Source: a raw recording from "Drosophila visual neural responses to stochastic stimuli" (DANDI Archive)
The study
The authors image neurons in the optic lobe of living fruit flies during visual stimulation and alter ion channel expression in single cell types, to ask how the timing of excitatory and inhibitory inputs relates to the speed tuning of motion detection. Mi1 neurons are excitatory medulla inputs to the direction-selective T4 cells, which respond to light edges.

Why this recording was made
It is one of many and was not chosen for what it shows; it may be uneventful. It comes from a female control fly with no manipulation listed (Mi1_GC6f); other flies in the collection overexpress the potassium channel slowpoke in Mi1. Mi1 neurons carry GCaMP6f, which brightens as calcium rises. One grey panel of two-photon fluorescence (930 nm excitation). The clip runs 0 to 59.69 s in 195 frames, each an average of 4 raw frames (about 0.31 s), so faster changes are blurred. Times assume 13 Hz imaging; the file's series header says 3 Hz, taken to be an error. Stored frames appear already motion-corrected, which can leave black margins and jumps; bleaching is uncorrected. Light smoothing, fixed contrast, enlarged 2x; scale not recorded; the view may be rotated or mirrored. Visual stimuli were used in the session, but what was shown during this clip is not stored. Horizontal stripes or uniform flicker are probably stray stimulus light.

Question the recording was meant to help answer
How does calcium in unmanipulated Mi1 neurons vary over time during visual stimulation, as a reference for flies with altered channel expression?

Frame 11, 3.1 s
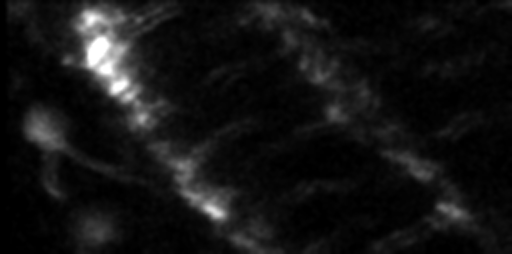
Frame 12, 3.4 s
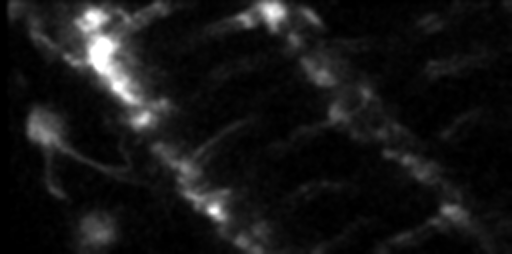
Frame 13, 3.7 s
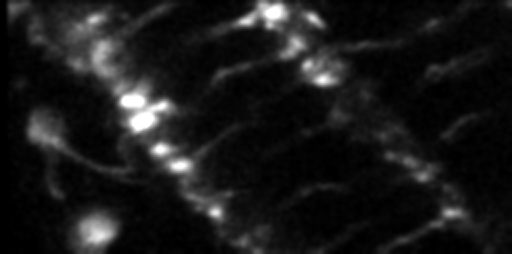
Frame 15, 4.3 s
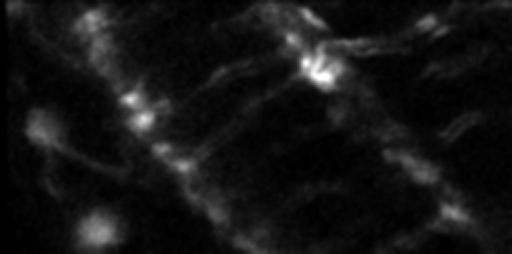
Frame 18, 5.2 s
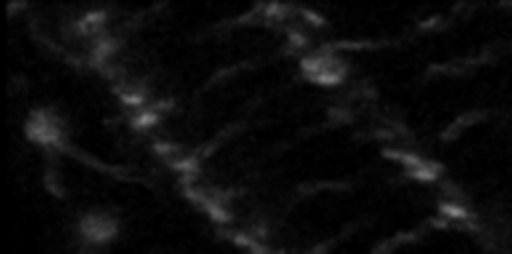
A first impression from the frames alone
Large calcium surges pass from column to column with no detectable display light, and the second one returns. Seen: before any stray light (first detectable at 14.2 s), the end M1 arbors flare at 3.1-3.4 s and the next arbors along at 3.7 s. From about 11.7 s the end arbors rise, the next ones surge at 12.3 s, and the end arbors flare again at 12.9 s. M5 clusters and connecting axon stretches take part. These are the brightest M1 events in the clip. Known: Mi1 is normally driven by light increments through the lamina. Inference: this may be spontaneous activity spreading between columns at roughly one group per 0.3-0.6 s, for example through electrical coupling, lamina or wide-field feedback. A dim moving stimulus or object that does not leak into the detector could also cause it. The two routes share an order, so a fixed pathway is possible, but two events are few.

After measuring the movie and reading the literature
Calcium sweeps likely follow something moving on screen
Two large calcium surges cross neighbouring visual columns of a fly brain, and the second mostly runs in the opposite order to the first, as expected if something bright crossed the fly's view in roughly opposite directions, though the record of what the fly was shown is missing.

The decisive tests, a stimulus log and unaveraged onset times, could not be run. Mi1 neurons each serve one column, so a light edge crossing the view should light columns in turn. The question is whether two early surges are that, or activity spreading by itself.

Both surges (2 of 2) are real. In the first, end M1 arbors reach dF/F 4.4-5.4 at frames 11-12, middle arbors follow at 13-14, and an M5 cluster peaks at 14. In the second, the middle arbors and that cluster peak at about 41-42 and the end arbors flare again at 43-44. No ROI-frame exceeds 1.5 in frames 18-36.

The reader's claim of a shared route fails on most measures, for this one pair of events. Of 91 ROI pairs, 50 reverse, 12 keep their order and 29 are unresolved. Event 1 matches event 2 played backwards (0.56, shuffle 95% level 0.18), not forwards (-0.01). Against this: half-rise times show no resolved reversal (28 against 20 pairs) because the end arbors rise twice in event 2; some window and weighting choices give only rho -0.40 to -0.54; an early test at unaligned lags was null; ROIs are not independent; and one other movie contains window pairs with equally high reversal. So the order differs, mostly reversed, but this is not a clean mirror image.

Context favours a display. The background doubles just after, and a roughly 10 s cycle follows, as in 4 of 5 other movies (9.9-10.0 s). In 3 movies, quiet halves hold at most 0.27% large ROI-frames. One other movie has a dark/light phase before its cycle, but showed flashes rather than sweeps. PMC13211874 and PMC10522332 describe moving edges used to select or classify cells.

Could processing have made it? Registration residue is at most 1 px and fixed contrast cannot create a sequence. Averaging 4 raw frames (0.31 s) blurs lags of one frame, and clipping touches 11 of 14 ROIs, so heights and fine order are uncertain. One optical plane may miss columns, which could make the spread look jumpier. The 60 s excerpt shows only two events and hides what came before.

Seen: two local sequences with mostly opposite order. Untested: cause and mechanism. I put a display-driven sweep at about 82%, spontaneous spread at 9%, a real object or eye movement at 8%. This is most likely an ordinary retinotopic response in one fly, of low interest; the stimulus order for raw frames 1069-1253 would settle it.

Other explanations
1) Spontaneous lateral spread (coupling, lamina or wide-field feedback), about 9%. For: no clear stray light; A-C lead by half-rise in both events, so a shared starting point is possible on that measure. Against: order mostly reverses; in event 1 H starts with B/C before the columns between them; at most 0.27% large ROI-frames in quiet halves of 3 movies. Darkness was untested, and two waves from different origins could also give opposite orders. 2) Real object, leg, reflection, or fly/eye movement over a fixed scene, about 8%. For: gives sweeps in either direction and double rises. Against: image shift at most 1 px; timing just before a stimulus change would be chance. 3) Artefact, about 1%: see full report.

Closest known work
Nearest opened: PMC13211874 (passages read): Mi1 GCaMP6f two-photon imaging, transient ON response to flashes, spatiotemporal receptive fields; moving edges in four directions used for T4/T5 cell selection. Same: cell, indicator, stimulus class. Differs: no single-trial sweep across Mi1 columns in the passages read. Left as new: only a single-trial view of an expected retinotopic response, no new mechanism. PMC10522332 (passages): 930 nm, 6-13 Hz, filters, ROIs classed by light/dark edges; T4/T5, HS, CH, not Mi1. PMC7069908 (passages): review, Mi1 as fast band-pass input to T4; no sweep. PMC5582866 (passages): stimulation of neighbouring single columns, T4/T5 recorded. PMC7485980 (two terms searched): serotonin; no Mi1 waves found. PMC6079023 (not opened, abstract): L1 stimulation lowers Mi1 calcium.

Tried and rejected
Motion (at most 1 px). Background as a stimulus monitor before 14.2 s: confounded with tissue brightness. First time-reversal test at unaligned lags: null, redone. Half-rise order: no reversal resolved. Extrapolating the later cycle backwards: period 10.08 s or 9.15 s by ROI choice, so not used. Sweeps in rec_15982440 frames 36-72: mostly near-simultaneous responses. Reversal index in other movies: usually low, but up to 0.73 in rec_15982309. Ten searches, including checks, gave no adult Mi1 waves.

